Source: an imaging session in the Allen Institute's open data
# Strong gratings silence the visual cortex cells that fire on grey and at the start of a run

The mouse in this session ran in fits and starts, setting off 258 times in about an hour. When it set off in front of a blank grey screen, a small group of neurons in its visual cortex often fired a large burst, even when nothing on the screen had changed. When it set off in front of a bold moving pattern, the same neurons did almost nothing.

That missing burst belongs to a wider pattern. The excitatory cells were, in total, about half as active under a slow, high-contrast grating as with nothing to look at. Yet the few that kept firing specified the grating's direction almost perfectly. Here a strong stimulus mainly changed which cells fired.

## The circuit and the experiment

Layer 2/3 of primary visual cortex receives visual input from layer 4 and the thalamus and passes its output to other cortical areas. It also receives signals about movement and arousal. Its excitatory pyramidal cells are held in check by local inhibitory neurons. Among these, somatostatin (SST) cells inhibit the pyramidal cells, and VIP cells inhibit the SST cells and so release that brake.

The mouse was a 102-day-old female whose upper-layer excitatory cells, marked by the gene Cux2, made the calcium indicator GCaMP6f. No inhibitory population was targeted. A two-photon microscope followed a patch 400 µm wide at eight depths from 75 to 250 µm, about 9.5 times a second.

The mouse was head-fixed and had no task. It watched gratings drift in eight directions, each for two seconds with one second of grey between. One series varied contrast from 5% to 80% at a drift rate of 1 Hz. The other varied drift rate from 1 to 15 Hz at 80% contrast. Each series ran twice, 34 minutes apart, and six minutes of grey divided the session. There were 1,120 trials, 25 of them blank. The mouse ran on its disc 54% of the time, in bouts that typically lasted five seconds.

The recording held 593 distinct cell bodies clear of the image edges. Of these, 324 produced at least ten clear calcium transients and are called active here. Just 27 cells supplied half of all the activity. Activity below means the average brightening due to transients, as a percentage of resting fluorescence (ΔF/F). It is an indirect measure that favours bursts over single spikes.

## 1. Contrast silences the cells that fire on grey

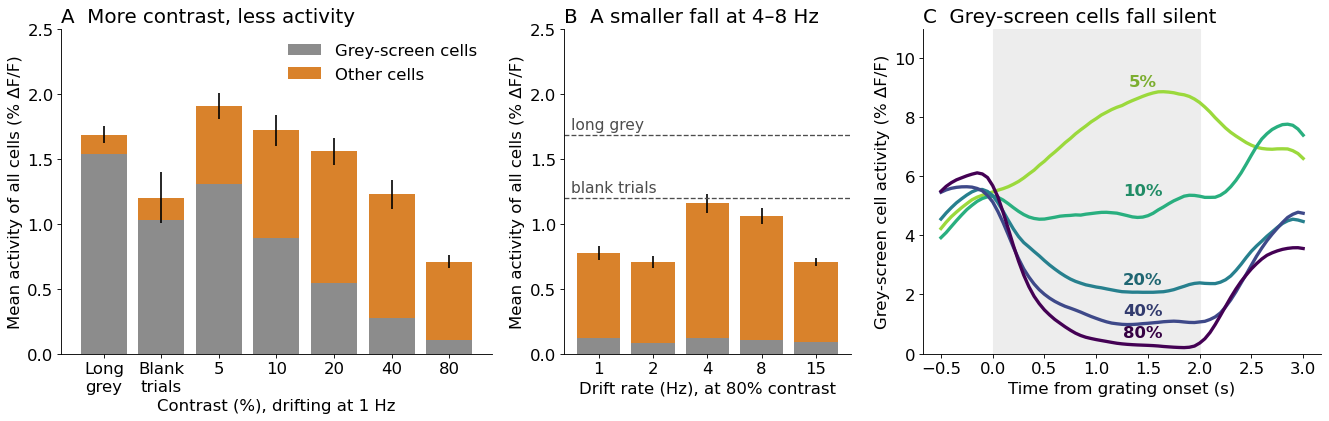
The population was most active under the faintest grating. Mean activity fell at every step, from 1.87% at 5% contrast to 0.71% at 80% (panel A). It was about 1.7% during the long grey period and 1.2% on blank trials. On average, 17 cells exceeded 10% ΔF/F during a 5% grating, and eight during an 80% grating. The fall depended on drift rate: at 4–8 Hz, strong gratings held total activity at 1.1%, close to the blank level (panel B).

The loss came from 110 cells, a third of the active population, that were more active on grey than under strong gratings. These grey-screen cells supplied 85–90% of all activity on grey, and just eleven supplied half. On trials not used to identify such cells, they kept 82% of their long-grey activity at 5% contrast, 50% at 10%, 25% at 20%, 14% at 40% and only 6% at 80%. A strong grating left them almost silent within a second, whereas under a 5% grating they climbed back towards their long-grey level (panel C). Every drift rate silenced them about equally. The other cells together did the opposite, rising above their grey level and peaking at 20% contrast.

Running does not explain the fall. From lowest to highest contrast, total activity dropped by 54% on running trials and by 74% on still trials. It dropped in both halves of the session, and by 45% when every active cell was given equal weight. The surrounding mesh of axons and dendrites, the neuropil, dimmed too, but the cells' decline survived subtracting that signal in full. One depth was an exception: at 250 µm, total activity was flat across contrasts.

Other work supplies a likely mechanism. With similar gratings, Millman and colleagues (2020, eLife) found that VIP cells respond at low contrast, SST cells at high contrast, and layer 2/3 pyramidal cells more strongly to low than to high. A handover from VIP to SST cells could produce the decline seen here. The surprise is how many cells fell below their grey-screen level, which that study found to be rare outside VIP cells. Its test was different and stricter, so the fractions cannot be compared directly.

## 2. A small group of cells marks the start of movement

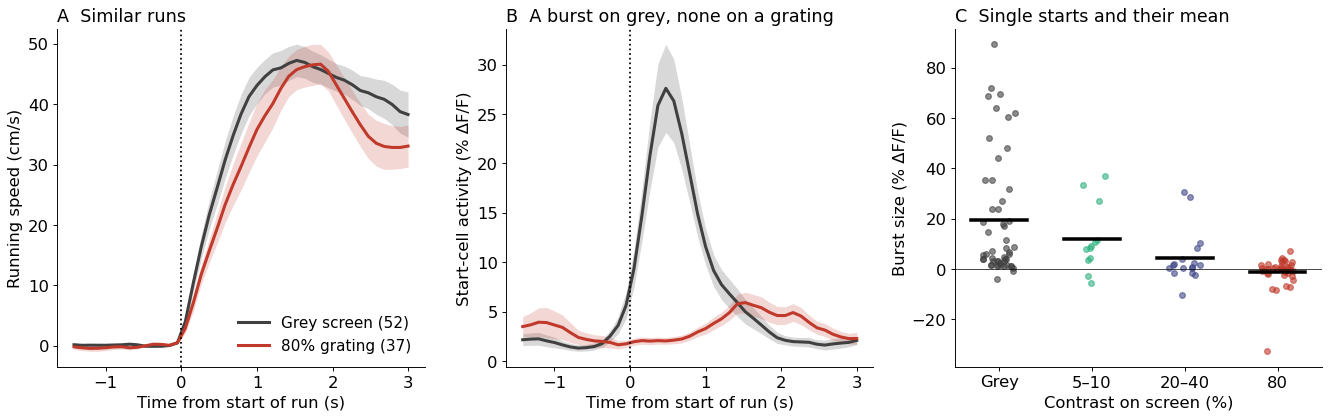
On 166 occasions the mouse began to run after at least three seconds of rest. Fifty-five cells, 17% of the active population, increased their activity at these moments, where chance would give about three. Seven decreased it. These start cells were scattered across the patch and occurred at every depth, and 32 of them were also grey-screen cells. Twelve supplied about four-fifths of the burst.

Their activity began to rise 0.1–0.2 s before the disc moved, had reached a quarter of its peak at the first detectable movement, and peaked 0.45 s later (panels A and B). So short a lead does not show that the cells foresee the run, because a mouse may shift its eyes or posture before its feet. Most grey starts fell in the gaps between gratings, where the next grating cut the burst short, so the average is half gone by one second. In the long grey period the burst was at least as large and was half gone only at about 1.5 s.

The cells mostly did not report running as such. On grey, their activity during steady running (about 4.5%) was close to that during stillness (3.6%) and far below the burst. Slower starts brought larger bursts (rank correlation about −0.4 with initial speed). Small twitches of the disc that never became a run brought bursts as large as real starts did, 14% against 15% across the 55 cells. Movement of the brain is an unlikely cause: the bursts had the shape of ordinary calcium transients, and otherwise silent cells showed no comparable events.

The trigger is therefore probably something that accompanies both a fidget and a departure. An eye movement is one candidate. Miura and Scanziani (2022, Nature) showed that neurons in mouse visual cortex respond around rapid eye movements even on a grey screen, through a non-visual input from the pulvinar nucleus of the thalamus. A brief surge of arousal, or a glimpse of the screen's edge as the eye moves, could also fit. No eye measurements were available to decide.

## 3. A strong grating removes the burst but spares the other effect of running

The size of the burst depended on what the screen showed (panel C). For starts not used to pick the cells, it averaged 19% on grey (52 starts; 95% interval 13 to 26). It was 12% at contrasts of 5–10% (12 starts), 4% at 20–40% (17 starts) and −1% at 80% (37 starts). Even on grey it varied greatly, with a median of 6% and a few very large events.

The runs themselves were alike, reaching 46 cm/s on grey and 43 cm/s under strong gratings. Nor did the grating's own timing explain the difference. Compared with the same moment of the same kind of trial when the mouse stayed still, a start added 19% on grey and about 2% under a strong grating. Twitches gave an independent confirmation: 35 on grey produced a clear burst, and 24 under strong gratings produced none.

Movement signals did not vanish from the whole circuit, however. Across all active cells, the rise at a start was only halved by a strong grating, and that difference was statistically uncertain. The neuropil kept about 60% of its rise. A different set of cells rose modestly at starts during gratings and not at starts on grey. Sustained running also roughly doubled tuned cells' responses to their favourite grating, by 2.2 times in the contrast series and 1.8 times in the drift-rate series. That gain is a standard result in mouse visual cortex. It did not need a grating: on steady grey, running nearly doubled the summed activity of the grey-screen cells that lacked a start burst, mostly through a few of them.

Movement thus had two separable effects: a brief burst in a few cells that gratings suppress, and a lasting boost in other cells, on grey and gratings alike. The simplest guess is that movement-related input arrives regardless of the screen, while visually recruited inhibition holds the start cells below threshold. No dedicated gate would be needed. In line with this, running modulates SST and VIP cells similarly on grey and during gratings (Pakan and colleagues, 2016, eLife). It also remains possible that the mouse moved its eyes differently when a grating was present.

## 4. Most direction-tuned cells prefer less than the highest contrast

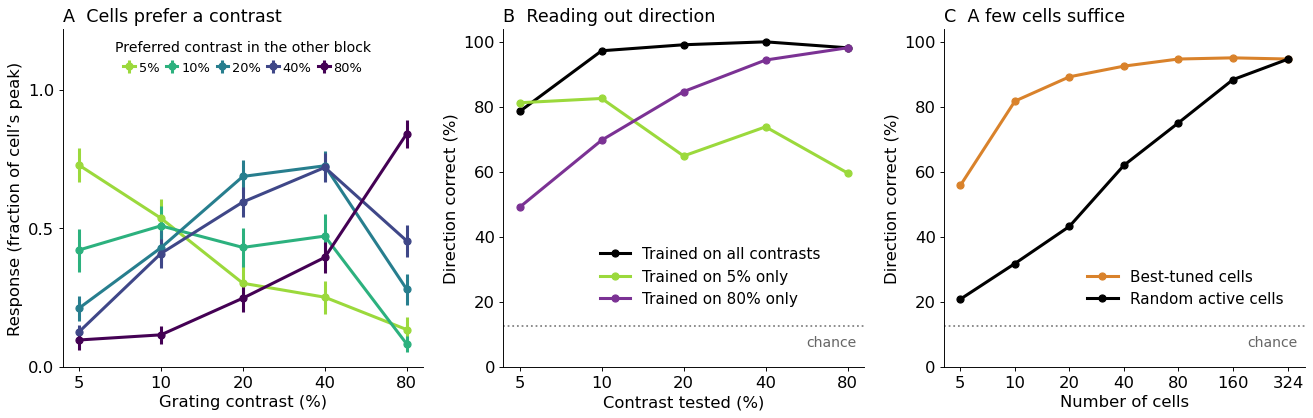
In all, 203 cells distinguished directions of drift in at least one series, 63% of the active cells. Of the 156 tuned in the contrast series, only 39 responded best at 80%. The others peaked at 5% (33 cells), 10% (18), 20% (29) or 40% (37).

Noise alone would scatter such peaks, but these preferences carried over from one block to the other (panel A). Cells that preferred a lower contrast in one block gave, in the other block, only 29% as much response at 80% as at their preferred contrast. In two-thirds of cases the response fell by more than half. The curves form roughly three overlapping families: falling, humped at 20–40%, and rising. The humped cells were already weak at 80% in the first half second, so they were not simply tiring during the stimulus. They showed the same hump on running trials alone.

Even a cell's favourite direction, then, can become a poor stimulus when it is made stronger. A plausible cause is that excitation saturates at modest contrast while inhibition, pooled over a large grating, keeps growing. Each cell would peak where its own excitation most exceeds that shared inhibition. Small gratings, which recruit less inhibition from the surround, might give quite different curves.

## 5. Ten to twenty well-chosen cells usually give the direction

Less activity did not mean less information about direction. From the active cells, the direction on a single held-out trial could be identified 79% of the time at 5% contrast, 97% at 10%, and 98–100% at higher contrasts (panel B). Chance is 12.5%, and running speed alone gave 12%. Accuracy was at least 99% at every drift rate, including 15 Hz.

The information was concentrated (panel C). Across contrasts, the ten best-tuned cells gave 82% correct and the best twenty gave 89%. Randomly chosen active cells needed to number 80 to reach 75%, and 160 to reach 88%. The full population was somewhat more accurate during running, 95% against about 89% when the mouse was fully still.

Because the responding cells changed with contrast, the code transferred only partly. A readout fitted at 80% contrast scored 98% there but 49% at 5%. One fitted at 5% scored 81% there and 60% at 80%. A downstream neuron could cope by pooling cells that share a direction but differ in preferred contrast, since a single readout fitted to all contrasts did well throughout.

Whether the mouse was running was harder to read: 77% correct from 80 random active cells and 88% from all 324, against a chance level of 50%. The background fluorescence of silent cells also gave 77%, so the running state is visible in diffuse signals or tissue movement as well as in the firing of particular cells.

## 6. Deeper cells carry more of the fast motion

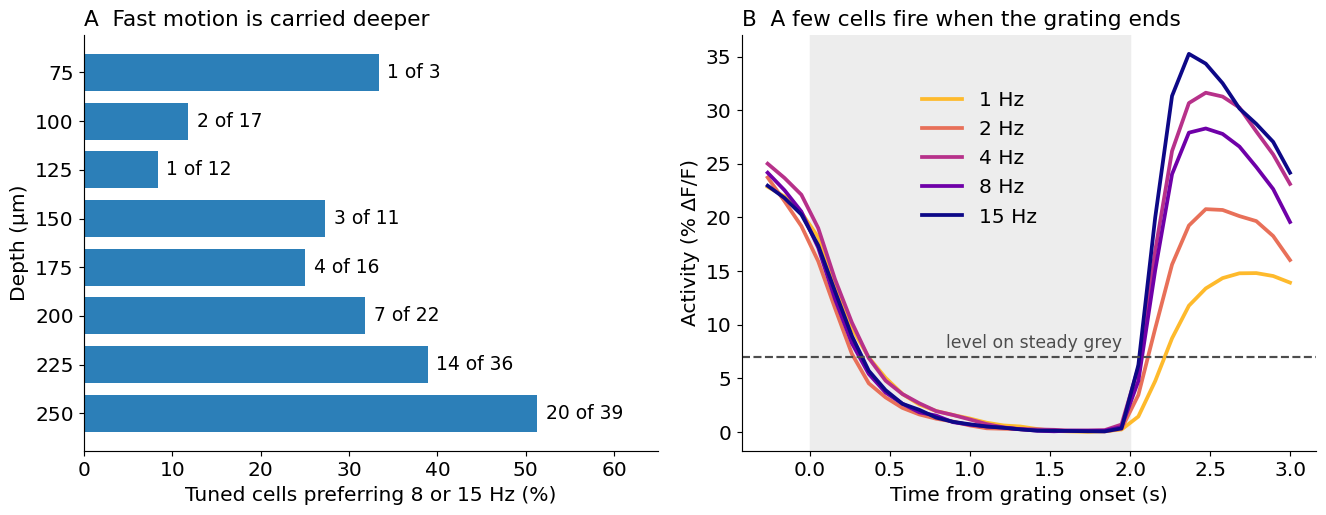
The layer was not uniform. Among tuned cells at 225–250 µm, 45% (34 of 75) preferred drift at 8 or 15 Hz, against 22% (18 of 81) nearer the surface. The share rose fairly steadily from about a tenth at 100–125 µm to a half at 250 µm (panel A), and the difference appeared in both blocks.

Direction-tuned cells were also commoner in the two deepest planes, 45% of all cell bodies against 28% above. Grey-screen cells made up 23% of active cells at depth and 41% above, but as a share of all cell bodies the gap was small and uncertain, 15% against 21%. Measurement noise was similar at the two levels. Preferred contrast showed no trend with depth.

Visual responsiveness is known to increase from layer 2 down to layer 4 (O'Herron and colleagues, 2020, eNeuro). The deeper cells here probably receive more direct input from layer 4 and the thalamus, which would help them follow rapid change. That is an inference from their position, and it rests on a single column of cortex.

## 7. A few cells announce that the grating has gone

About a dozen cells fired hardest just after a grating disappeared (panel B). Fourteen did so in the first drift-rate block and fifteen in the second, with eleven in common. They were nearly silent late in the stimulus, at 0.2%, and became active within about 0.2 s of its end.

This was more than a return to baseline. On held-out trials their activity reached 29% after gratings of 4–15 Hz, four times their level of 7% on steady grey. After a 1 Hz grating it reached only 13%. The response occurred whether the mouse was running or still.

Slow and fast gratings both silenced these cells, yet fast ones left a much larger aftermath. Fast drift may hyperpolarise them more deeply, which calcium imaging cannot see, and so cause a stronger rebound. Alternatively, they may inherit an offset response from earlier in the visual pathway. Either way, the one-second grey gap was not a neutral baseline for this circuit.

## 8. Direction preferences hold while responses to faint gratings grow

Across the 34 minutes between repeated blocks, a tuned cell kept exactly the same best direction in 81% of comparisons in the contrast series and 85% in the drift-rate series. Chance was 13–14%. Best drift rate was the same in about 72% (chance 24%). Best contrast was the same in 51% (chance 19%) and within one step in 86%.

Most of the disagreement was ordinary trial-to-trial variability. A typical cell's full pattern of responses correlated at 0.73 between the early and late contrast blocks, against 0.74 between random halves of the same trials. For drift rate, the figures were 0.82 and 0.85.

One change was systematic. The centre of the cells' contrast curves moved towards lower contrast by a fifth to a third of a doubling, and it did so on running trials alone as well. Responses to 5–20% gratings grew by about 60%, while those to 40–80% changed little. Lingering adaptation to strong gratings would be expected to reduce sensitivity to faint ones, which is the opposite. The shift was already under way within the first block, before the long grey period, and a slow change in arousal might be responsible. One plausible reading is that direction is fixed by a cell's wiring, while contrast preference depends on a balance of excitation and inhibition that can shift.

## What this session adds up to

In this one mouse, upper visual cortex had different active populations for different screens. On grey, a minority of cells supplied most of the firing, and some of them burst when the animal stirred. As the contrast of a slow grating rose to 20–40% they gave way to direction-tuned cells, and at 80% many of those dropped out too. The few that remained still identified the direction almost without error.

That one growing source of inhibition underlies the silenced grey-screen cells, the lost start burst and the humped contrast curves is a hypothesis. It makes a clear prediction: silencing SST cells during a strong grating should restore all three kinds of firing together.

